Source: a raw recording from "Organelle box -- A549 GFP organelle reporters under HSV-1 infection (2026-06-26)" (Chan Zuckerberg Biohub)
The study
Live A549 human lung adenocarcinoma cells, each well carrying one GFP-tagged organelle marker, are left uninfected or infected with mCherry-tagged herpes simplex virus 1 (HSV-1) at MOI 3 and imaged on a spinning-disk confocal every 3 h.

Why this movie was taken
It is one of 32 infected fields (wells B1 and C1) filmed with this marker, alongside 9 uninfected fields (well A1), in a collection of organelle reporters under infection. It was not chosen for what it shows. This field is in infected well B1. Top left: GFP-tagged NPM1, a nucleolus marker (maximum projection, which may not span the cells' whole depth). Top right: label-free phase, one plane. Bottom left: the virus's mCherry, which fills infected cells, one plane. Bottom right: Hoechst (DNA), one plane. There are only 7 frames, at 0, 3, 6, 9, 12, 15 and 18 h after virus was added; cells can move, divide or detach unseen between them. Scale 0.352 µm per pixel. Fluorescence is shown at gamma 0.7 with fixed contrast, and the brightest parts can saturate. No correction for bleaching, drift or focus was added.

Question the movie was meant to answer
Do the NPM1 signal, the DNA stain, cell shape and the viral mCherry signal change over 18 h after HSV-1 is added, and if so when and in which cells?

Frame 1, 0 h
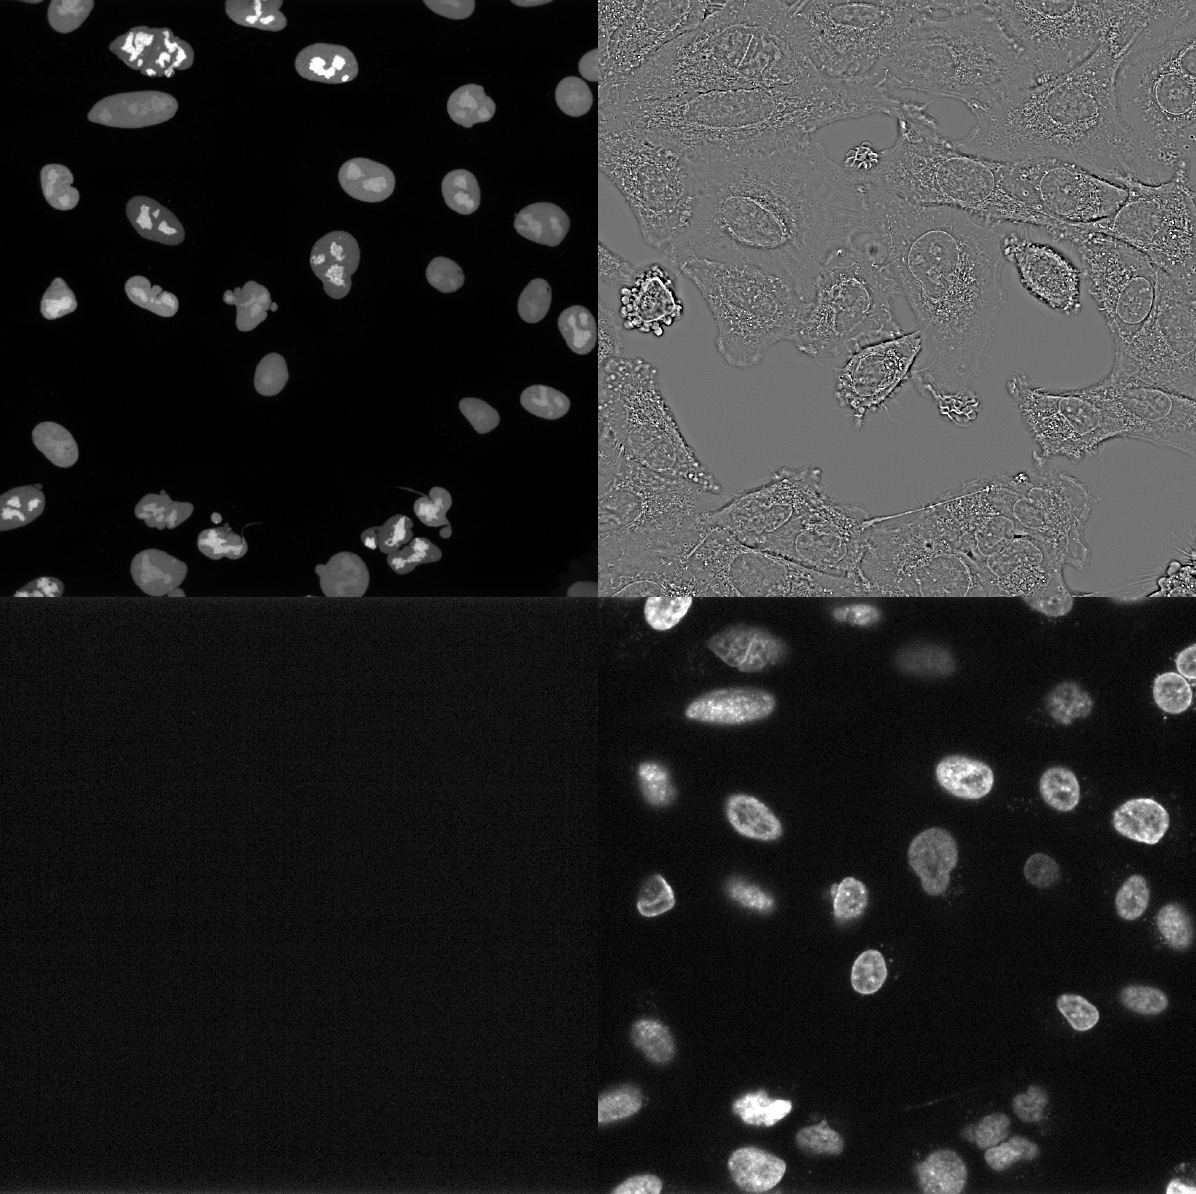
These A549 lung carcinoma cells are at the start of infection: no viral mCherry rises above background, as expected before incoming HSV-1 genomes have been expressed. NPM1 normally concentrates in the nucleolus's outer granular component, where it binds rRNA and ribosomal proteins during ribosome assembly, while exchanging with a nucleoplasmic pool. Here it fills one to several irregular nucleoli per nucleus over a dimmer nucleoplasm, and Hoechst shows DNA-poor holes in several nuclei where nucleoli exclude chromatin.

The population is already uneven. Some nuclei hold intense, sharply bounded NPM1 bodies, whereas others are nearly uniform. Strong nucleolar contrast appears in about 60% of nuclei here but in essentially all nuclei of three uninfected fields at the same time, so this is not a perfectly matched baseline; a difference between wells, reporter level or a very early effect of the inoculum could explain it. Several nuclei are lobed or carry small satellite bodies, and fine NPM1-positive threads extend from some in the lower cluster; these are probably micronuclei and bridges left by faulty divisions in this aneuploid line. Most cells are flat and spread around open gaps, but a few are contracted or blebbing, too early to blame on viral replication.

HSV-1 replicates its DNA in the nucleus. In other work its replication compartments expand there, push chromatin to the rim (PMC6832731) and nucleolar proteins including NPM1 are redistributed (PMC3019417), so the test is whether NPM1 and DNA reorganise as mCherry appears, cell by cell.

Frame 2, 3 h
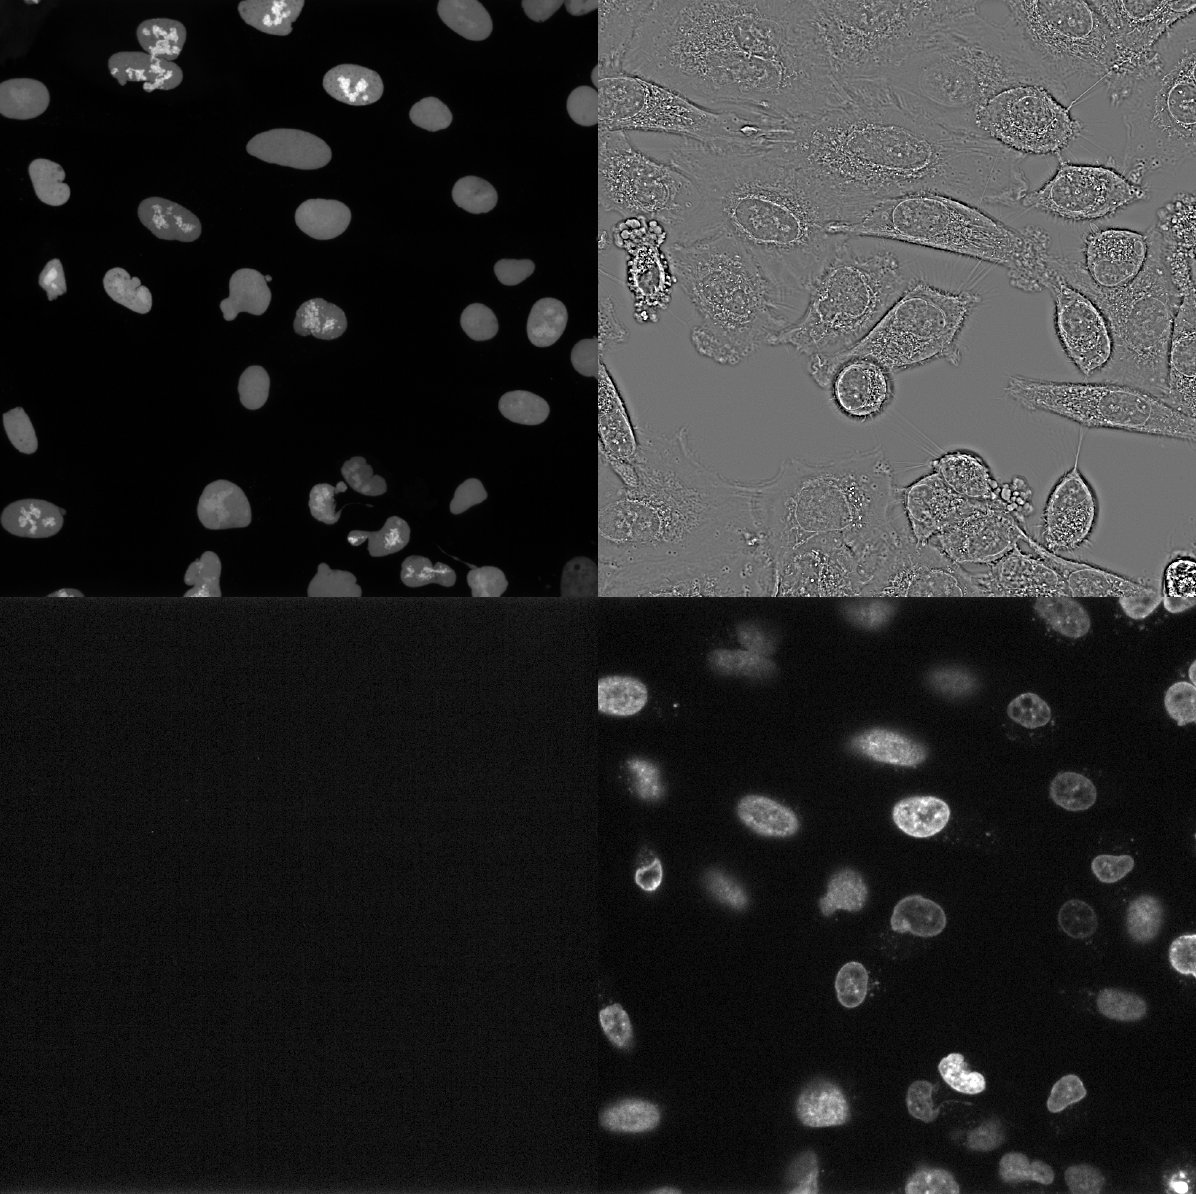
The nucleoli of many cells are losing NPM1 before any virus-encoded mCherry is detectable. The share of nuclei with NPM1 concentrated well above the nucleoplasm falls from about 94% to 47%: mid-field and right-hand nuclei that held distinct nucleoli at 0 h now show NPM1 spread almost evenly through the nucleoplasm. Because this is a projection, focus alone is unlikely to explain it. Other nuclei, including several near the top and in the lower cluster, keep clumped NPM1, often as smaller, broken patches. DNA is also smoother with a thin rim in some nuclei, and one small nucleus has several round DNA-poor holes; with Hoechst taken in one plane, these are not yet clear replication compartments.

Several flat cells have narrowed or rounded, leaving thin retraction fibres, so adhesion and the cytoskeleton are changing too.

Uninfected fields filmed with the same reporter and interval keep nucleoli in at least 89% of nuclei and spread further over these 3 h, so light, Hoechst and imaging alone do not explain either change; early infection probably acts while mCherry lags. In other work the HSV-1 protein UL24 is sufficient to move NPM1 out of nucleoli (PMC3019417), making it a candidate, though nothing here reports it. A difference in how the wells were handled remains possible.

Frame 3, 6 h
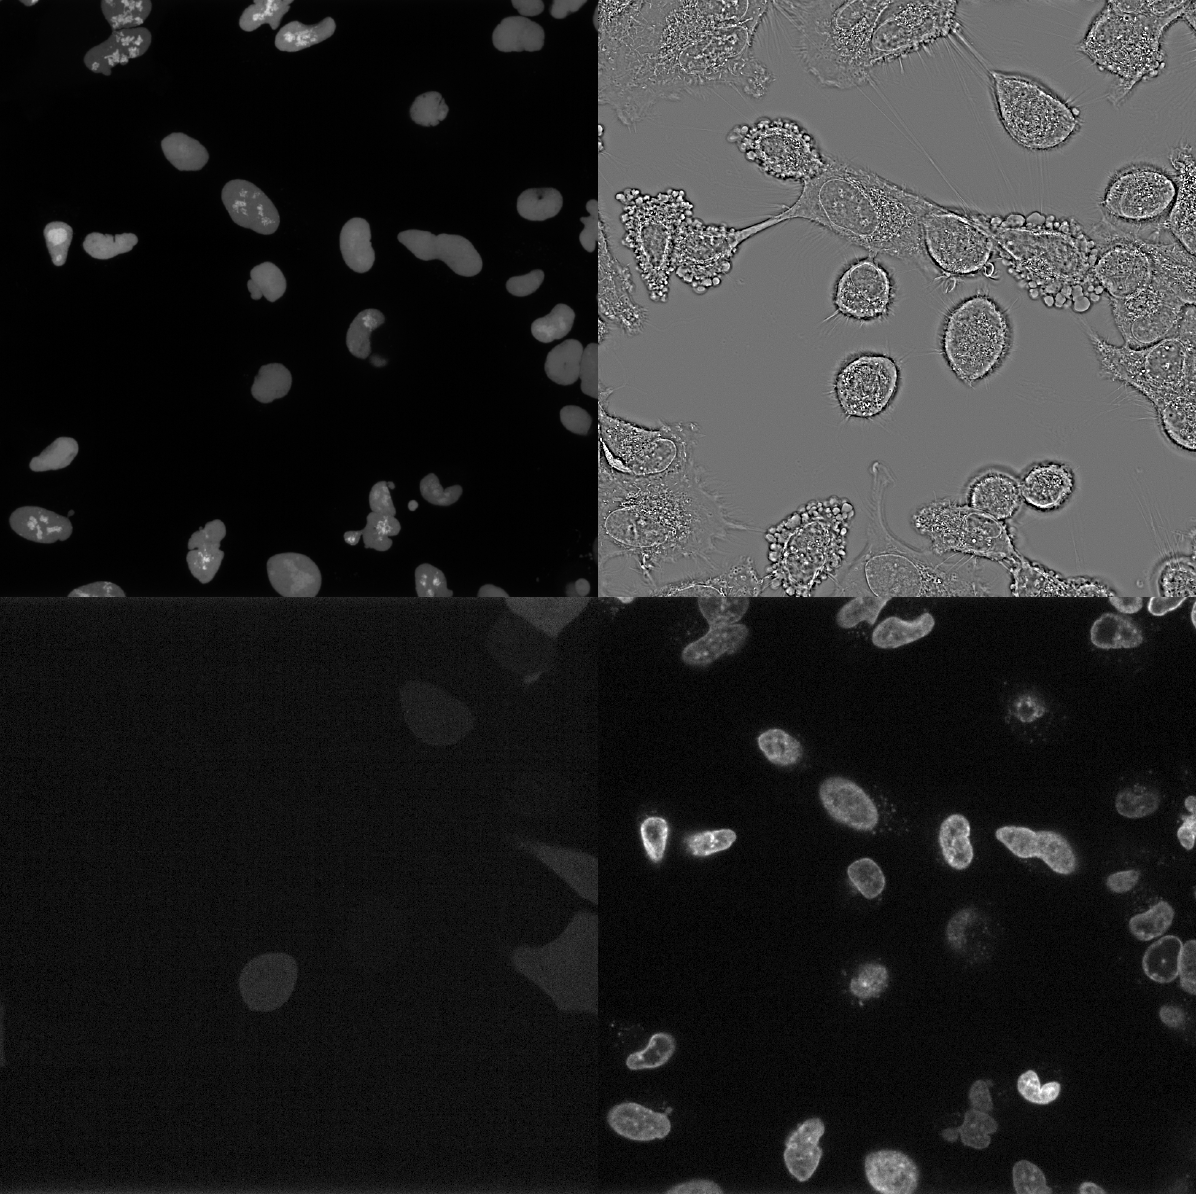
Virus-encoded protein is now detectable: mCherry fills about seven cells, faintly in some, mostly toward the right side, and two more are barely above background, so infection is advancing unevenly despite the shared start. The central and upper positive cells have rounded or tapered, but several on the right stay angular and spread. Positive cells whose nuclei can be matched have largely diffuse NPM1. Two appear traceable by position: the round central cell and the upper cell whose small nucleus held DNA-poor holes at 3 h. Both had already lost distinct nucleoli, so NPM1 dispersal preceded detectable mCherry there. That order is not universal, since a contracted mid-field cell barely above background still holds an NPM1 clump.

That upper nucleus now has one central DNA-poor hole, and two other mCherry-positive nuclei have hollow interiors with DNA at the rim. This strengthens the case for viral replication compartments displacing chromatin, though one-plane Hoechst cannot prove it.

NPM1 is also diffuse in several mCherry-negative nuclei, probably at an earlier stage, because uninfected nuclei at this time nearly all keep nucleoli. Flat mCherry-negative cells include several that keep clumped NPM1. Retraction has widened the gaps: cell cover has dropped from about 73% to 53% of the field in 3 h, while uninfected cells close theirs. The heavily blebbing cells lack clear mCherry, so blebbing, probably from actomyosin contraction, does not track reporter expression.

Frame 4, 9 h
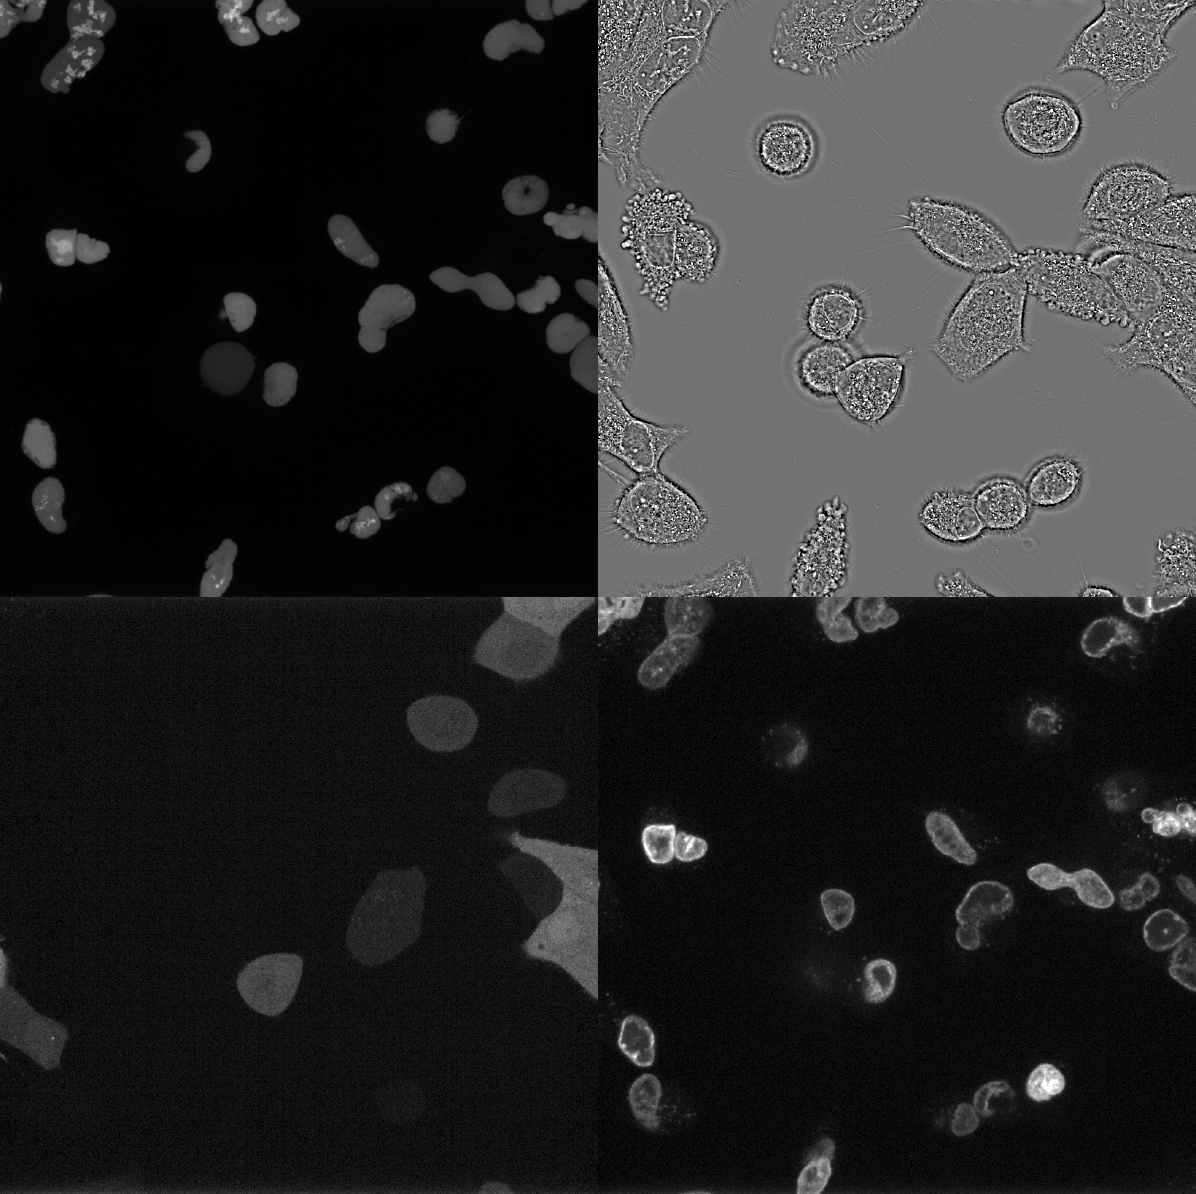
Viral gene expression is accelerating and spreading: about a dozen cells now contain mCherry, up from about seven, and those positive at 6 h are several times brighter. In the traceable central cell, DNA that was granular at 6 h now surrounds a DNA-poor interior. Its angular neighbour, probably the mid-field cell that was barely positive and still clumped at 6 h, is now clearly positive, and its large hollow nucleus has DNA at the rim and diffuse NPM1. Similar nuclei in other positive cells make replication compartments pushing chromatin outward the best explanation.

NPM1 is diffuse in most positive nuclei, but a faintly positive cell in the lower cluster keeps clumps, so dispersal need not always come first. Conversely, a bilobed mCherry-negative nucleus has diffuse NPM1 and fairly even DNA; nucleoli persist in nearly all uninfected nuclei, so early infection is more likely than imaging stress. Top-edge negative cells keep their clumps.

One rounded, negative cell has dim NPM1 throughout. Dividing cells in the uninfected fields look like this, with NPM1 filling a rounded cell around condensed chromosomes, so mitosis is the likelier reading, though this cell's DNA is too far out of focus to confirm it and lost nuclear integrity remains possible. Several positive cells stay spread and angular.

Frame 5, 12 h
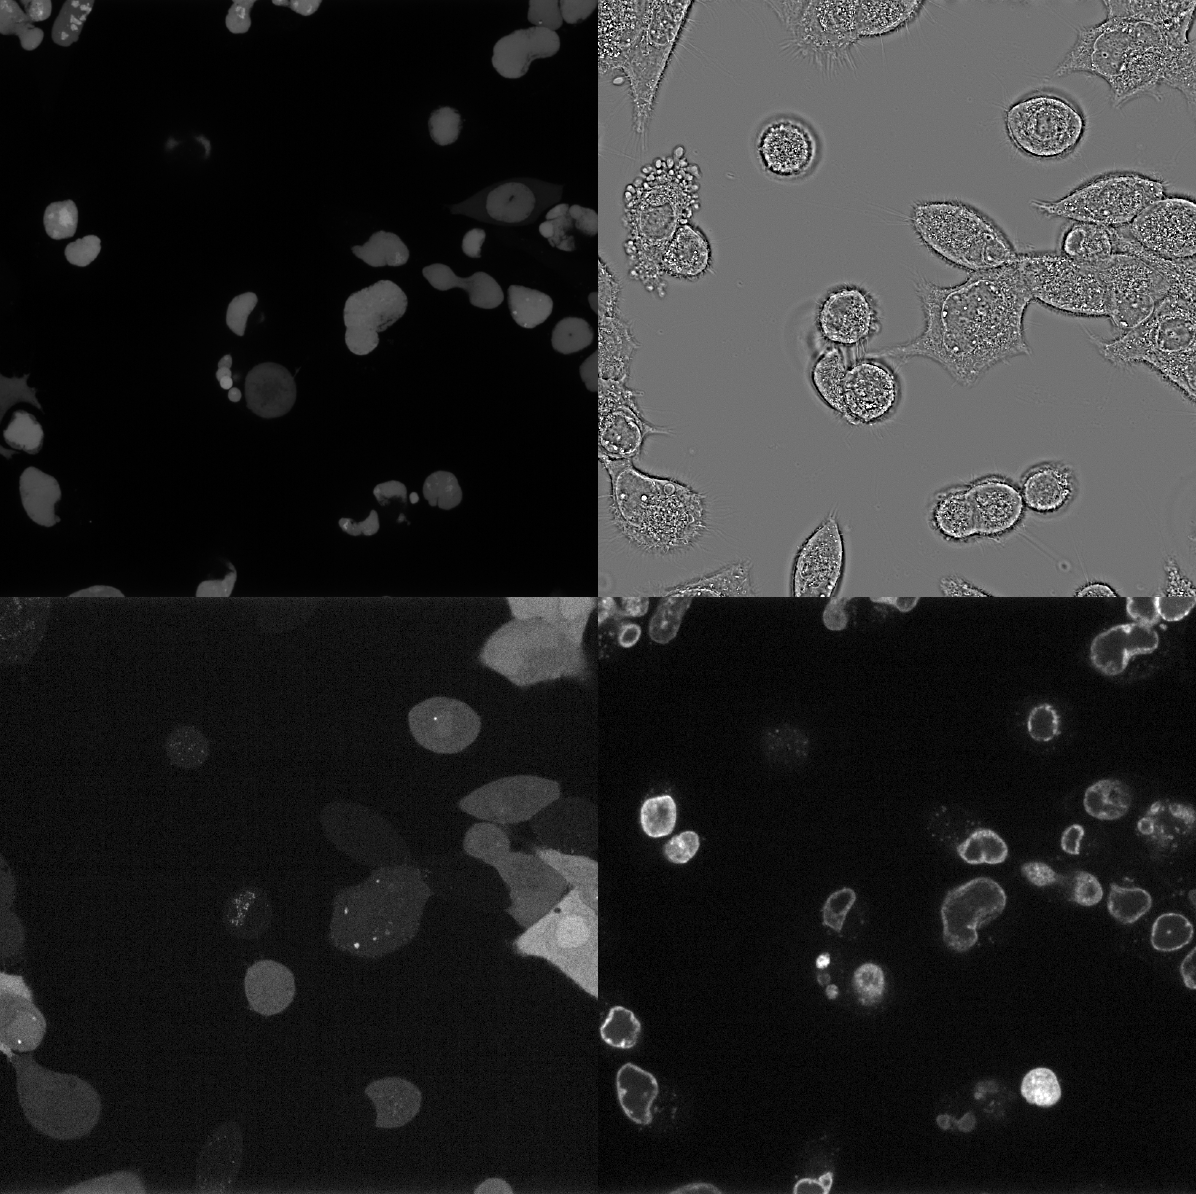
Viral gene expression has reached roughly twenty cells, nearly twice as many as at 9 h, and chromatin rearrangement is following. In the lower-left cell, NPM1 clumps disperse as mCherry appears and DNA becomes a rim around a hollow interior. The elongated central nucleus hollows out and loses most of its remaining clumps while mCherry is still faint, supporting early growth of replication compartments. A clump-bearing nucleus at the top left remains in a cell with little or no mCherry. In the angular central cell, a small round neighbour and one left-edge cell, mCherry now also gathers in bright foci.

NPM1 now also reaches the cytoplasm of several positive cells: one spindle-shaped cell on the right, one at the left edge and the now-rounded central cell. Brighter mCherry cells lack this, arguing against bleed-through. In uninfected fields cytoplasmic NPM1 is mostly seen in rounded dividing cells and in pairs resembling new daughters; the spindle-shaped cell is neither and keeps an intact nucleus, so nuclear leakage or altered transport is likely there. Mitosis remains possible in the round cell, though it lacks the condensed chromosomes of uninfected divisions.

Its neighbour, probably the negative cell with NPM1 throughout at 9 h, now holds several small DNA- and NPM1-rich bodies, consistent with micronuclei after failed mitosis or apoptotic fragmentation. The blebbing pair on the left remains mCherry-negative.

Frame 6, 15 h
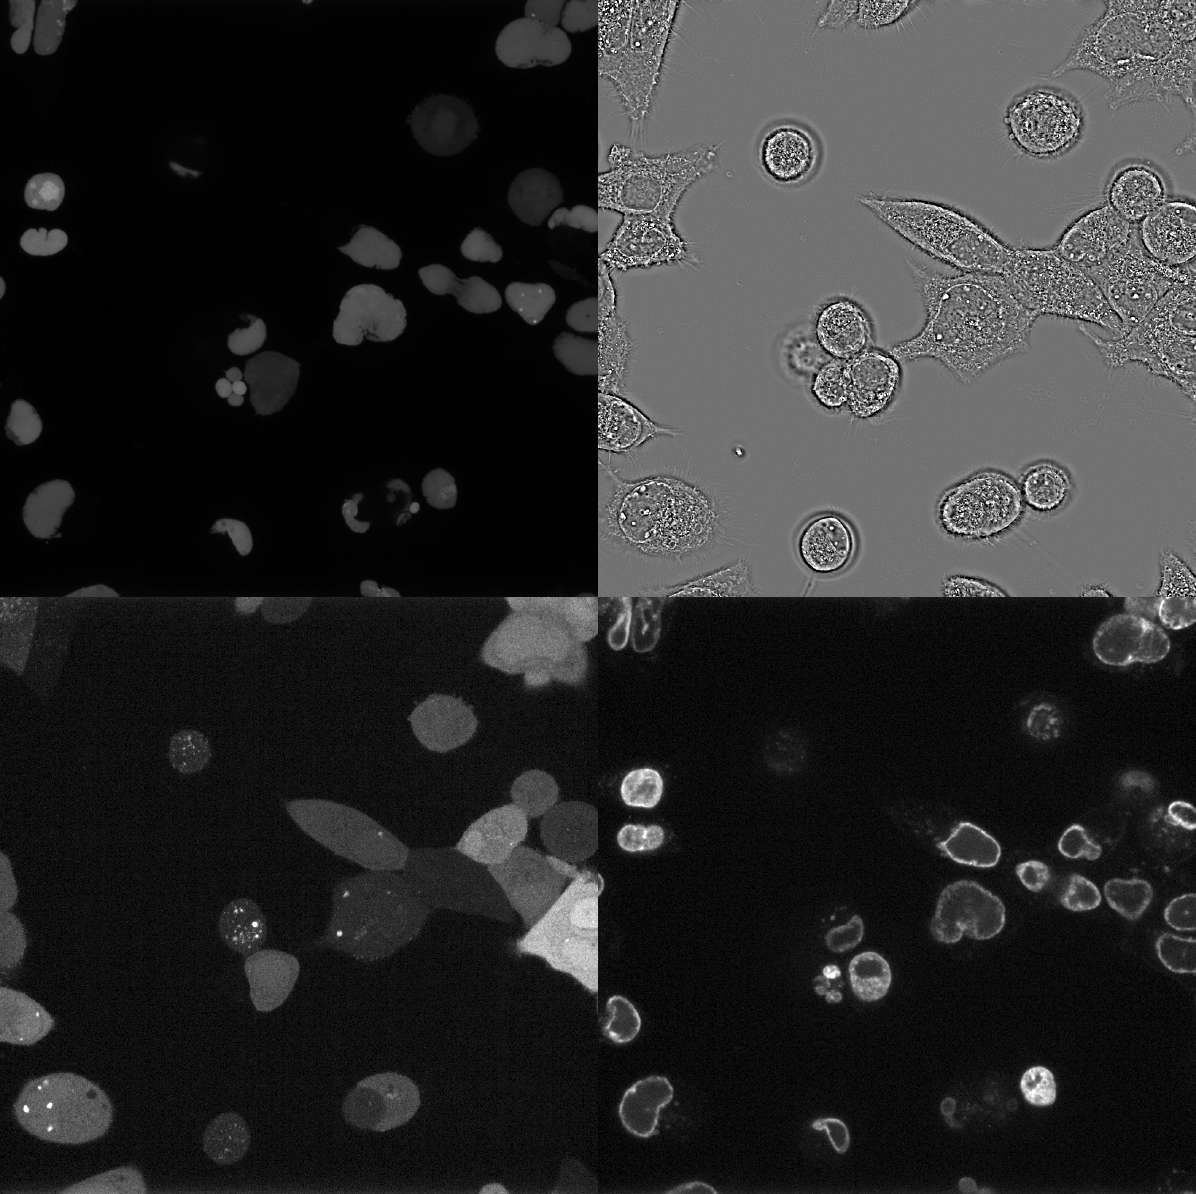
Late infection is now breaching nuclear compartmentation in more cells. The rounded upper-right cell held NPM1 in its nucleus at 12 h, but dim NPM1 now fills the cell while its DNA rim has become speckled and broken, so nuclear leakage is likely. The spindle-shaped cell with cytoplasmic NPM1 has probably become the round cell beside it. The central round cell has kept NPM1 throughout for 3 h, with DNA still bounding a hollow, which makes the mitosis I allowed unlikely.

Later-expressing cells are following. The top-left nucleus has lost its clumps and gained a DNA rim as faint mCherry appears, and the bilobed nucleus now lies in a faintly positive cell, favouring early infection over stress. mCherry brightens in the elongated cell.

The blebbing pair, probably the same cells, has respread without mCherry. One keeps NPM1 clumps, so blebbing was reversible. In the lower cluster, an mCherry-poor cell appears engulfed or overlapped by a positive neighbour.

